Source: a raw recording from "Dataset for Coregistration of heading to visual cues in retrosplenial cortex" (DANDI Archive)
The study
Awake mice are head-fixed under a two-photon microscope inside an air-floated circular chamber with visual cues on its wall. A motor turns the chamber and the mouse walks along with the floor, so its heading relative to the cues changed while its head stays still. The study asks how retrosplenial cortex aligns the sense of heading with visual landmarks.

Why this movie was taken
It is one of many recordings, from a session in which the wall cues were swapped between recordings (here: stars); the clip was not chosen for what it shows. Female mouse SKKS089 (TITL-GCaMP6s, Slc17a7-Cre); excitatory cell bodies and neuropil express GCaMP6s, which brightens when a neuron fires. One fluorescence panel, 1.82 µm per pixel (about 690 µm across). Clip 0 to 53.7 s, 180 frames, about 0.3 s apart. Chamber still 0.0 to 3.8 s, then turning at about 20 degrees/s from 3.9 s to the end; back at the starting heading at 21.8 and 39.7 s. Whether the lights were on is not recorded. Each frame averages 3 raw frames; pixels binned 2x2, lightly smoothed, fixed contrast. Motion and bleaching are not corrected; the picture may be rotated or mirrored.

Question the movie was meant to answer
Does the activity of individual retrosplenial neurons relate to chamber rotation or to the mouse's heading relative to the cues, and if so, how?

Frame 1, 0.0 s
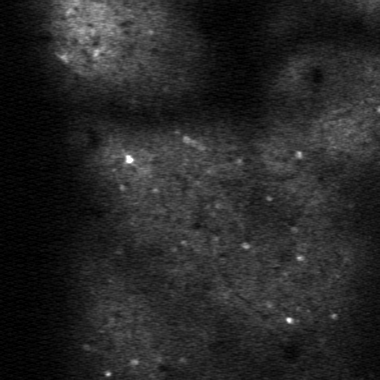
This is the retrosplenial cortex of an awake mouse, where excitatory neurons combine head-direction signals, known from other work to arrive from the anterior thalamus, with visual and self-motion input. This plausibly helps anchor the sense of heading to landmarks. GCaMP6s in these cells brightens as spikes let calcium in, then fades over a second or more, so bursts are readable but single spikes mostly are not.

Rotation will soon sweep the mouse through all headings, one turn every 18 s. A heading-tuned neuron should fire at the same heading on each lap, whereas one driven by rotation or walking should change when turning starts, whatever the heading.

The chamber is now still, and the population looks sparsely active: about a dozen compact spots, the larger ones near soma size (10-15 µm), stand out from dim, diffuse neuropil, the mesh of dendrites and axons. One neuron is far brighter than the rest; it may be firing, or may simply hold high resting calcium or more indicator, which one frame cannot decide. A short, elongated signal about 40 µm long is probably a dendrite. The broad dark bands are probably shadows of surface vessels, so silence there means little.

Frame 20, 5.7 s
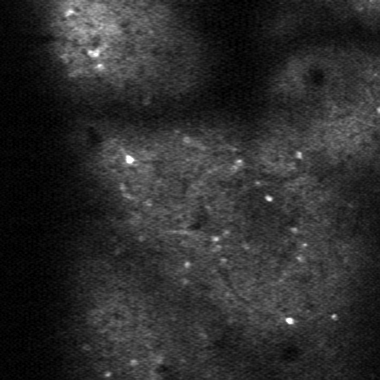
Within two seconds of the chamber starting to turn, a wider set of neurons becomes active. Most of the change falls between 5.4 and 5.7 s, about 35 degrees on: roughly a dozen scattered spots brighten together, including the cell in the dim patch right of centre, a small group near the middle and others in the bright upper patch. The neuropil between them brightens by 15-20% in the same step, and a thin process, probably a dendrite or axon, appears. Tissue slips by less than 1 µm meanwhile, so firing driven by walking, arousal or rotation is a good candidate, as is tuning to the heading just reached; one pass cannot separate them. A small change of focal depth cannot be excluded.

Not all activity follows rotation. The elongated dendrite had faded by 3 s, and one cell to the right of centre had brightened by then. One central spot fades from 4.5 s and is half gone by 5.7 s, a pace that suits calcium clearance. The brightest neuron stays bright throughout, favouring high baseline calcium or indicator over a brief burst.

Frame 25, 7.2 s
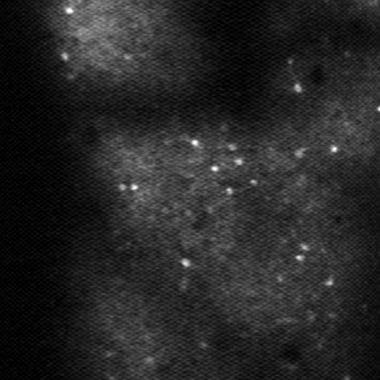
The brain is most likely sliding along the focal axis as the mouse is turned and walks, so different cells are entering the imaged plane. Between 5.7 and 7.2 s, heading about 35 to 65 degrees on, the set of bright cells is largely replaced. The brightest soma in the left of the central patch is dim by 6.3 s and gone by 6.6 s, and the bright one near the bottom halves between 6.3 and 6.6 s, faster than GCaMP6s normally fades after firing. Meanwhile other spots emerge, including a row in the upper central patch, and the small dark profiles, probably nuclei or small vessels, blur out of the neuropil. The field slips sideways by only 4-5 µm, less than a cell body, which fits a mainly axial shift.

Some newcomers may also be firing: one lower central cell brightens through 6.9 s, then dims, but crossing the focus would look the same. The brightening at 5.7 s came before this slip, so movement need not explain all of it. The neuropil has dimmed back by 7.2 s, as calcium clearance or the new depth would produce. No heading or rotation tuning can yet be assigned.

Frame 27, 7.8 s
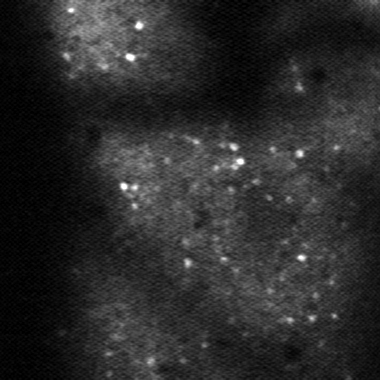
The imaged plane jumps again between 7.5 and 7.8 s, so this abrupt reshuffling is better explained by brain movement than by a new ensemble firing at about 75 degrees from the start. Gains far outnumber losses: two somata in the bright upper patch, several in the upper central patch and a row near its lower edge brighten, while a few toward the right edge fade. In the neighbouring pair at the left of the central patch, the dim cell becomes bright as its partner dims. GCaMP6s can rise in 0.3 s with a burst, but it rarely falls that fast.

Structure changes too: one upper central soma gives way to a short oblique process, probably its dendrite, and the neuropil regains fine dark profiles. That hints at a partial return toward the depth held around 6.3-6.6 s, with only 1-2 µm of sideways slip. The neuropil also brightens by about 15%, so some of the newly bright cells may be firing as well as coming into focus, but a single pass cannot show heading tuning.

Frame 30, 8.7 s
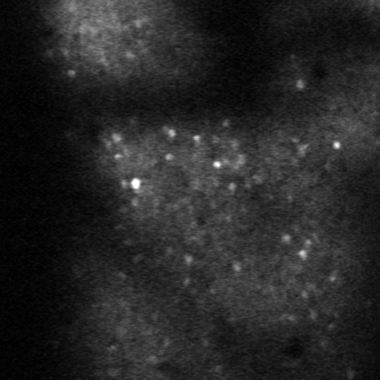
The imaged plane is probably sliding back toward the depth it held before the 7.5 s jump, so brain movement still explains the changes better than a new ensemble tuned to about 95 degrees from the start. The last exchange runs in reverse: in the neighbouring pair at the left of the central patch, the left cell fades from 7.8 s and the right-hand one dominates by 8.4 s. The oblique process rounds into a soma-like spot, the right-edge cell regains signal, and a few cells along the upper central patch reappear. Somata in the bright upper patch and the row near the lower edge fade, so losses outnumber gains and the count of bright cells falls by about half.

This return is more gradual than the jump, with the largest loss from 8.4 to 8.7 s and about 6 µm of sideways slip in all. The pair's alternation therefore probably reflects cells at different depths, not mutual suppression. Its brighter member may also be firing, but separating that from focus needs repeats at matched depth and heading.

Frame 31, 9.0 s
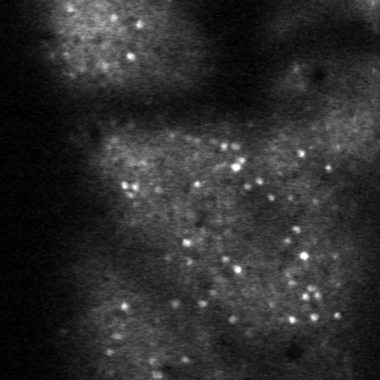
The brain has most likely jumped along the focal axis again, back toward the depth it reached at 7.8 s, so the burst of new cells at about 100 degrees from the start is not good evidence of a heading ensemble. Much of that earlier set returns together within 0.3 s: somata in the bright upper patch, the row near the lower edge, and the left member of the neighbouring pair, whose partner dims. Meanwhile the bright right-edge cell and the upper central row lose signal faster than GCaMP6s normally decays. The whole field slips back sideways by about 6 µm, which shows that the brain itself is moving.

Focus may not be the whole story. More somata are now bright than at 7.8 s, including two lower cells visible before the jump, and the neuropil between them brightens by about a fifth. In other work, walking bouts coincide with strong activity in many cortical neurons (PMC11136495), so a shared burst of firing is plausible here. Two jumps about 1.2 s apart suggest recurring body movement, perhaps stepping or bracing as the floor turns, rather than slow drift.

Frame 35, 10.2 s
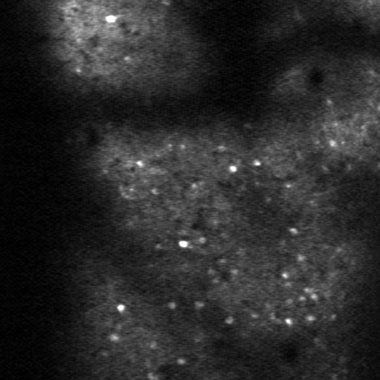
A burst of activity across the population is probably peaking and starting to clear, although the plane is still settling as the heading passes about 125 degrees from the start. The neuropil reaches its brightest at 9.3 s, nearly 30% above its level at rest, and then dims steadily to 10.2 s along with most somata. From 9.6 s cells fade almost in place, which suits GCaMP6s clearing after shared firing, perhaps driven by the body movement that jolted the brain.

Before that, some cells still trade places. Between 9.0 and 9.3 s the left member of the left pair and several upper-patch somata lose signal while others gain and fine dark profiles, probably small vessels or unlabelled nuclei, sharpen. Structures slip sideways by about 6 µm over the interval, so focus contributes here. New cells then emerge at the left of the central patch by 9.6 s and beside the bright upper central soma by 9.9 s.

Two somata, one in the upper patch and one in the middle, are bright by 9.0-9.3 s and stay bright against the general fading, making them candidates for continued firing.

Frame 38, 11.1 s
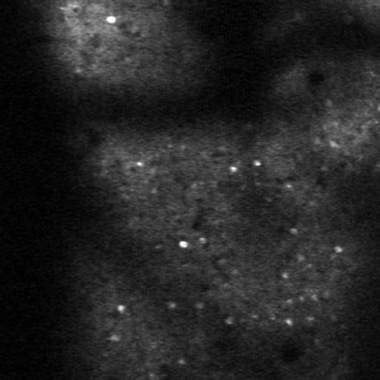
The imaged plane has steadied, so single-cell changes are easier to read as the heading passes from about 125 to 145 degrees from the start. Most somata keep their positions to within about 2 µm, with no field-wide exchange of cells. Against this, one neuron near the right edge of the lower central patch brightens in place, from barely visible at 9.9 s to strong by 10.8 s, while most neighbours dim. This is the best candidate so far for firing, since a rise of this pace fits a GCaMP6s response. If it is heading-tuned, it should brighten again near 28.6 and 46.5 s.

The neuropil and many somata fade gradually while fine dark structure hardly changes, as expected if calcium clears after the shared burst. A slight residual depth drift could add to this: a few lower central spots dim by 10.5 s as a thin dark profile, probably a capillary, emerges there. The two bright candidates, in the upper patch and the middle, persist, which suggests sustained firing or high baseline signal.

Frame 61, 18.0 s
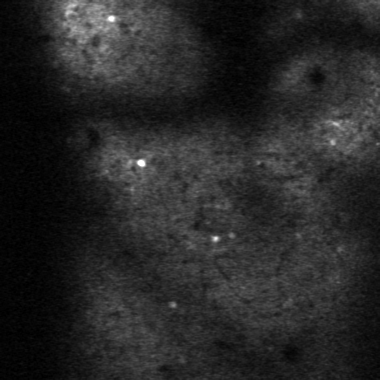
Most of the visible population falls dim over about three seconds, probably because calcium is clearing after the earlier shared burst, as the heading goes from about 145 to 280 degrees. From 11.1 to 14.4 s, most somata in the middle and lower field fade in place, including the right-edge candidate for firing after its peak near 11.7 s. The fine dark profiles keep their pattern meanwhile, so the plane has moved little; a slow depth drift may add to the loss.

The bright middle neuron fades too, so its earlier persistence did not mean lasting high activity or baseline; the upper-patch candidate stays bright.

Three neurons go against the trend. A neuron in the bright right-hand patch brightens in place from 11.7 to 12.3 s, about 160 degrees on, then decays over several seconds, a good GCaMP6s response. The left soma of the central patch grows into a bright, full one by 15.0 s, and a new middle cell appears between 14.4 and 15.6 s. Both persist at 18.0 s, through sustained firing or better centring. If they are heading-tuned, the first should brighten again near 30 and 48 s and the other two near 32-34 s.

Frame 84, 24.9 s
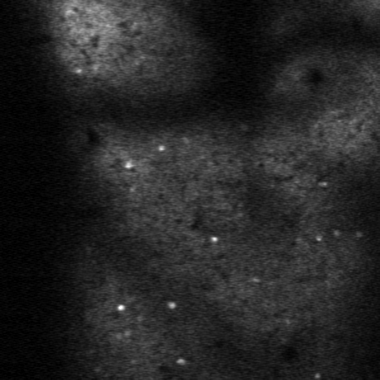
The population turns over slowly as the mouse passes its starting heading, going from about 280 degrees to about 60 degrees into the second lap. Fine dark structure changes only gradually, so individual firing and clearing, plus some axial drift, could both contribute. The bright upper-patch soma fades by 21.6 s and the left soma of the central patch by 24 s, while several lower and right-hand cells emerge. Just beside that left soma, a neighbour brightens as it dims and is bright from about 21 to 24 s.

One lower-left neuron stands out: it is dim at 19.2 s, bright by 20.4 s and still bright at 24.9 s. The rise suits a GCaMP6s response, but the plateau would need firing across roughly 90 degrees of heading, so a cell held in focus fits as well. It was also bright at 9-11 s, between about 100 and 145 degrees, which argues against one preferred heading. If it is tuned, it should rise again near 37-38 s.

The middle neuron dims in place until 22.5 s and recovers by 23.7 s, near 40 degrees. It first appeared beyond 200 degrees, so narrow tuning to a single heading looks unlikely, though focus may explain either brightening.

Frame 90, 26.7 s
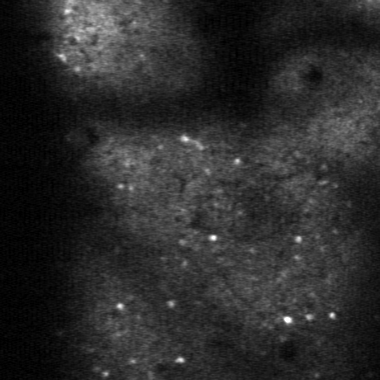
The imaged plane is probably drifting back toward the depth it held at the start, as the heading passes from about 60 to 100 degrees into the second lap, and some cells may be firing as well. The two bright cells at the upper left fade as new ones appear. Between 26.1 and 26.4 s, with about 2 µm of slip, several cells gain signal together, and the neuropil brightens by almost a tenth to 26.7 s. The lower-left neuron and its neighbour dip and recover by 26.7 s, too quickly for calcium alone.

One neuron near the lower edge brightens in place over about 1.2 s from 25.5 s, joined by two neighbours. A process in the upper central patch, probably a dendrite, grows from a spot into a curved line. The pace fits GCaMP6s, or slow focusing.

Both the brightest lower-edge neuron and the process sit where a bright neuron and the elongated dendrite were seen in the still chamber at the starting heading. Their return near 100 degrees therefore points to a shared depth rather than to this heading, though firing may add to it. The third lap, near 43.4-44.6 s, offers a further test.

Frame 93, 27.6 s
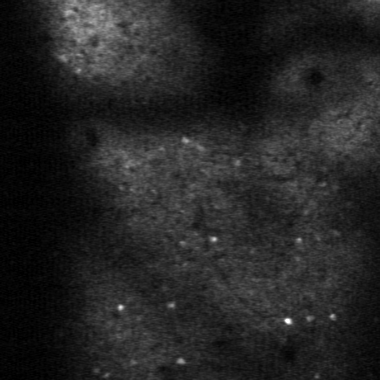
The small rise in activity subsides as the heading passes from about 100 to 115 degrees into the second lap, probably mainly through calcium clearance. Between 26.7 and 27.0 s structures slip sideways by about 2-3 µm, but only a few cells lose much signal and the fine structure hardly changes. The left pair, the small soma right of the process and the middle neuron then go on dimming over the following 0.6-0.9 s, and the neuropil falls back with them by nearly a fifth. This shared, gradual decline in place suits GCaMP6s clearing after a brief common rise, with slight defocus possible.

The process fades over the same period, its thin curved part before its brighter end, as either falling calcium or slow defocus would produce. The lower-edge neighbours also dim.

The lower-left neuron and the brightest lower-right one stay bright, so the loss is uneven across cells: these two may still be firing, or may simply hold higher baseline calcium or remain well centred in focus.

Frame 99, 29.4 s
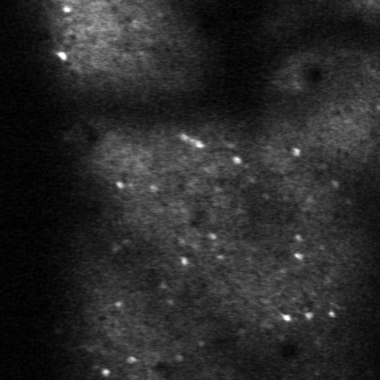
The population grows again as the heading passes from about 115 to 150 degrees into the second lap, probably through renewed firing before another brain movement. From 28.2 to 29.1 s, two somata in the upper patch, the left pair, several cells right of centre and the process brighten together, and the neuropil brightens by about a tenth. Fine dark structure stays the same over this second, so a new layer of cells is not needed to explain the rise.

A quicker step after 29.1 s shifts structures sideways by about 5 µm and blurs the fine dark profiles of the upper patch, dimming the middle and lower-left neurons while another central cell brightens. The lower-left neuron's long plateau therefore probably owed much to staying in focus.

At this heading on lap one most cells were dimming, which argues against a population response locked to heading. The right-edge candidate from lap one does not brighten near its predicted 28.6 s; its position stays at background while other right-hand cells rise. That weakens its case for tuning, although a different depth could hide it.

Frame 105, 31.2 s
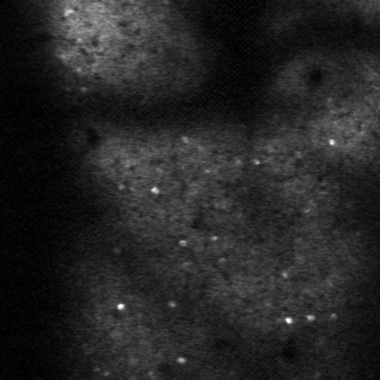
The brain jumps along the focal axis once more and a shared burst of activity probably follows, then clears, as the heading passes from about 150 to 190 degrees into the second lap. Between 29.4 and 29.7 s the two upper-patch somata and most of the process lose signal, the left pair dims, and the lower-left neuron and a middle cell become bright. Fine dark profiles sharpen at the same moment. Because the lower-left neuron recovers within this one step, focus probably explains its on-off changes better than heading does.

The neuropil peaks at 29.7-30.0 s, about a fifth above its quiet level, and has fallen back by 31.2 s. From 30.3 s the same cells hold their places and fade with it, which suits calcium clearance. Against this, a neuron in the bright right-hand patch appears at 30.0 s, is bright by 30.3 s and persists, and a smaller cell right of the process rises alongside it. The first is probably the neuron that brightened in place near 160 degrees on lap one, so it meets its 30 s prediction, although it rises just after the jump with many others. The next test is near 48 s.

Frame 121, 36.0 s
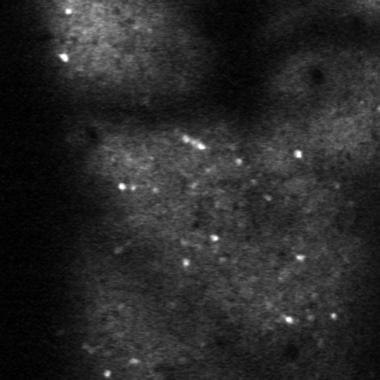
Two neurons brighten against a quieting population as the heading goes from about 190 to 285 degrees on lap two, before the brain probably slides axially again. Most cells fade over the first second, but a left central neuron and the middle neuron brighten almost in place by 32.7 s. The left one is brightest near 34.5 s, about 255 degrees, a pace that suits GCaMP6s. It sits where the brightest neuron of the opening frames was, which shone steadily in the still chamber and on to 35 degrees, and it is not the left soma that was bright at 15-18 s. Tuning to one heading near 255 degrees is therefore unlikely.

The middle neuron is probably the one that appeared between 235 and 325 degrees on lap one, so it meets its prediction, but it was also bright between about 40 and 150 degrees on this lap. The process dips with it at 33.9 s and recovers, so shared focus or shared activity could contribute.

From 35.1 to 36.0 s, somata in the upper patch, the left pair and several central and right-hand cells emerge while the left neuron vanishes and fine dark profiles blur, suggesting a depth shift. The process is now bright near 285 degrees, as well as near 100 and at rest, so no single heading fits it.

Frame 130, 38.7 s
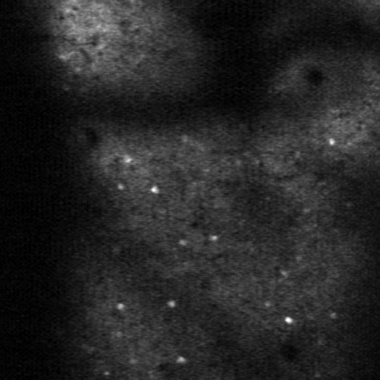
The brain jumps along the focal axis between 36.0 and 36.9 s, and a shared burst of activity probably follows and clears as the heading goes from about 285 to 340 degrees on lap two. The process, both upper-patch somata and the bright right-hand soma fade while left central and lower-left neurons emerge. Surviving cells slip sideways by roughly 7 µm and mostly return, and fine dark profiles sharpen. The neuropil peaks at 36.9 s, nearly a fifth above its quiet level.

From 37.2 s the cells hold position, so the gradual dimming of the neuropil, the lower-left neuron and one of the two middle cells suits calcium clearance. The other middle cell holds roughly steady. The right-patch neuron also appears by 37.2 s and persists; its earlier brightenings came near 160-170 degrees, so this one near 310 degrees argues against a single preferred heading.

The lower-left neuron met its 37-38 s prediction, but it rose in the jump with many others, so support for tuning is weak. The left central neuron that emerges here also brightened after the 29.4 s jump, and it is not the one that was brightest near 255 degrees.

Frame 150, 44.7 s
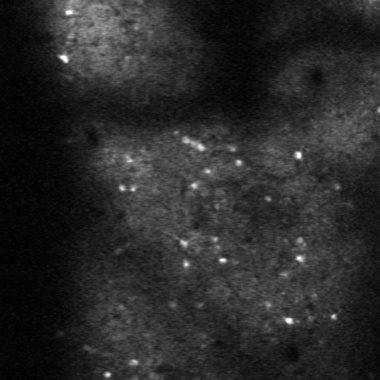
Most of the visible population goes quiet as the mouse passes its starting heading into lap three, then many cells reappear by about 100 degrees. Fine dark structure is stable until about 42 s and then changes clearly, so slow axial drift probably drives much of this second phase.

From 38.7 to 41.7 s several cells fade almost in place, as calcium clearance would produce. One left central neuron instead brightens by 39.6 s and stays bright until about 43 s, from about 0 to 60 degrees. It sits where the brightest neuron of the opening frames was, and where a neuron was bright near 255 degrees on lap two; between 0 and 60 degrees on lap two it was dark. Firing is plausible, but no single heading fits. It fades by 43.8 s as both upper-patch somata, the left pair and many central cells emerge over about two seconds. A middle cell with fine processes appears as its neighbour dims, another sign of changing depth.

The process returns within 75-105 degrees, but only part of the lower-edge row brightens. Because the process builds from 39.6 s, was also bright near 285 degrees and at rest, and peaks with many cells, shared depth explains it better than heading tuning.

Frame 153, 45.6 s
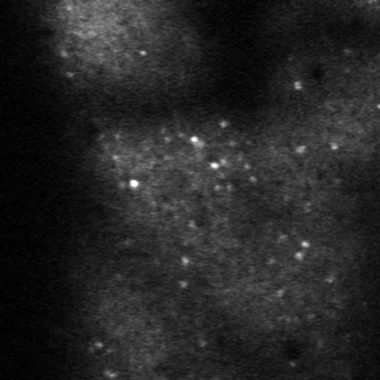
The brain most likely jumps along the focal axis again between 45.0 and 45.3 s, as the heading goes from about 105 to 110 degrees on lap three, so the turnover is poor evidence of a heading ensemble. The lower-edge and lower-right neurons vanish in that step, faster than GCaMP6s normally clears, and both upper-patch somata weaken, then nearly disappear by 45.6 s. The left pair swaps to its right member. The process shortens toward a round spot, and just below it a barely visible neuron becomes bright as its neighbour disappears. Cells and dark vessel profiles also slip together by about 6 µm.

The fine structure now resembles that of the first excursion, at about 6.6-8.7 s, when the same right member of the pair and the same round spot were bright. The brain seems to have been pushed to a similar depth both times. Lap two had no comparable jump near this heading, only a gradual dimming, so a movement tied to one chamber angle is not supported.

The newly bright neuron and the pair's right member stay bright, so both may be firing, but better centring would look the same.

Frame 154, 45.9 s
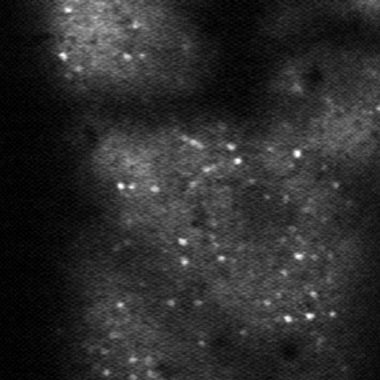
The brain jumps back along the focal axis within this single 0.3 s step, at about 125 degrees into lap three, undoing much of the loss that began at 45.0 s, and a shared burst of firing may be starting. Upper-patch somata, several middle and lower-left cells and a row of neurons near the lower edge appear together, and the neuropil brightens by nearly a fifth. The left pair swaps dominance to its left member, and the round spot in the upper central patch lengthens into the oblique process again. Structures also slip sideways by roughly 5-6 µm.

The bright neuron below the process gives way to a thin oblique segment, probably a neurite, and the pair's right member dims. Both fall faster than GCaMP6s usually clears, so focus probably explains more of their brightness than firing does.

The left member, lower-edge row and upper-patch somata also appeared together at 7.8 and 9.0 s. Their shared return at another heading suggests cells grouped by depth, or cells recruited together when the mouse jolts, weakening the case for heading-locked recurrence.

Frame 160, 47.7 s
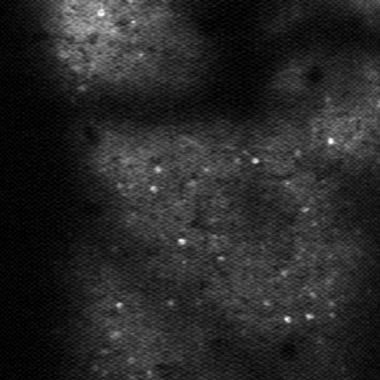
A shared burst of activity probably peaks just after one more shift of the plane, then clears, as the heading goes from about 125 to 160 degrees on lap three. Between 45.9 and 46.2 s the process and a bright right-hand soma fade, the left pair weakens and fine dark profiles sharpen, while the middle cell brightens as the one below it dims. At 46.2 s the neuropil is nearly 30% above its quiet level, as it was at 9.3 s, and again the peak comes about half a second after the largest displacement.

From 46.2 s cells hold position while most somata and the neuropil fade together over one to two seconds, which suits calcium clearance after common firing. Walking or a startle-like movement would explain both the jolt and the burst. Against this, an upper-left-central neuron and a small cell right of the process rise over 0.3-0.9 s; both may be firing.

The right-patch neuron and small cell, if the same as on lap two, return before their predicted 48 s, about 35 degrees early and with the shared burst, so common drive or depth explains them better than heading. The right-edge candidate shows no clear rise at 46.5 s, further weakening its tuning.

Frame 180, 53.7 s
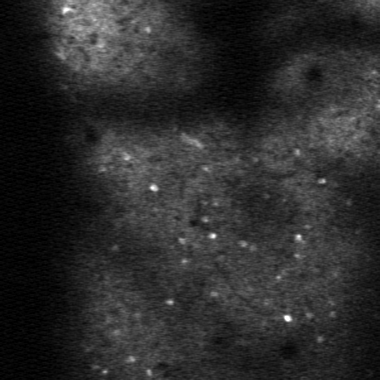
Activity falls and then recovers as the heading goes from about 160 to 280 degrees on lap three, mainly through calcium clearance, with some depth drift at the end. The right-patch neuron and the small cell right of the process fade over two to four seconds, slowly enough for calcium decay. By 49.8 s, a right-central pair and a lower-right cell have appeared; the pair persists. A left central neuron flashes on between 50.4 and 50.7 s, near 225 degrees, and decays in place by 52.8 s, one of the clearest single-cell GCaMP6s responses in the clip; it is bright again at 53.7 s.

That neuron is not the lap-two candidate. The cell that was brightest near 255 degrees on lap two brightens only partly here, at a similar depth, so it fails its lap-three test. A middle neuron brightens between 51.9 and 52.2 s, near 240 degrees, as on both earlier laps, but it has been bright at other headings too, and the process and a lower-edge neuron rise soon after it. The process recurs near 280 degrees as on lap two, but was also bright near 100 and at rest, arguing against a single preferred heading.

The clip ends without showing reliable heading or rotation tuning; separating firing from brain movement needs motion correction and laps matched for depth.

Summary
Retrosplenial excitatory neurons combine head-direction, visual and self-motion signals, known from other work, and GCaMP6s reports their bursts as rises that fade over a second or more. With the chamber still (0.0 s), about a dozen cells and a probable dendrite stood out from dim neuropil. Within two seconds of turning (5.4-5.7 s), scattered cells and neuropil brightened together before the brain visibly slipped, which walking, arousal or rotation could cause.

Two processes then alternated. The brain jolted, mainly along the focal axis, in steps near 7.5-9.0, 29.4, 36.0-36.9 and 45.0-46.2 s: cells appeared or vanished together in 0.3 s, fine dark profiles blurred or sharpened, and tissue slipped by up to about 8 µm. Losses this fast outpace GCaMP6s decay. After each jolt, neuropil and many somata stood brighter together (neuropil up by about 20-30% at 9.3, 29.7, 36.9 and 46.2 s), then faded over one to two seconds.

That fading happened in place, with fine structure almost unchanged (9.6-12, 30-32, 37-39 and 46-49 s), so it is probably calcium clearing after shared firing. A few cells brightened against the trend (12.0, 34.5, 50.7 s) and are the best candidates for individual firing.

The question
This movie does not answer it. No neuron showed convincing heading tuning over nearly three laps, and activity on one lap did not predict activity at the same heading on the next better than at other headings. The 9.0 and 26.7 s frames, at nearly the same heading (about 100 degrees), show very different cells, probably at different depths. The process is visible at 0.0 s (start, still), 26.7 s (about 100 degrees) and 53.7 s (about 280), so it fits neither a single heading nor rotation alone. The left central neuron bright near 255 degrees on lap two (34.5 s) was also the brightest cell in the opening frames and near 0-60 degrees on lap three, and rose only partly when 255 degrees came round again. A right-patch neuron brightened near 160-170 degrees on laps one and two, but also near 310. Rotation had one onset, confounded with walking and arousal. Tuning may exist, but this clip cannot reveal it.

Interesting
1. Brain jolts and population bursts come together, with neuropil peaking about half a second after the largest displacement. Main peaks fell near 108, 165, 306 and 132 degrees, so they follow no single heading; another recording of this mouse shows the same coupling at other headings, while two recordings from other mice were steadier. A bout of walking or struggling probably drives both, as walking bouts activate many cortical neurons (PMC11136495) and behaviour can shift the brain axially by several micrometres (PMC7318612). Confidence is moderate, since a depth change could add to the brightening. Film the body, and track depth with an activity-independent marker.

2. One lower-right neuron is bright in the 0.0, 9.0, 26.7, 34.5 and 53.7 s frames, yet nearly invisible from about 14 to 25 s and during the jolts. It may hold high calcium or indicator and leave the imaged plane, or fire in long episodes. I am fairly sure of its recurrence, not its cause. Image a depth stack, then record its spikes.

3. The process in the upper central patch brightens along much of its length, at rest and at several headings. It may be a dendrite with calcium events separate from its soma, or one tilted through the plane. Confidence in independent events is low. Trace it to its soma and image both simultaneously with a structural label.

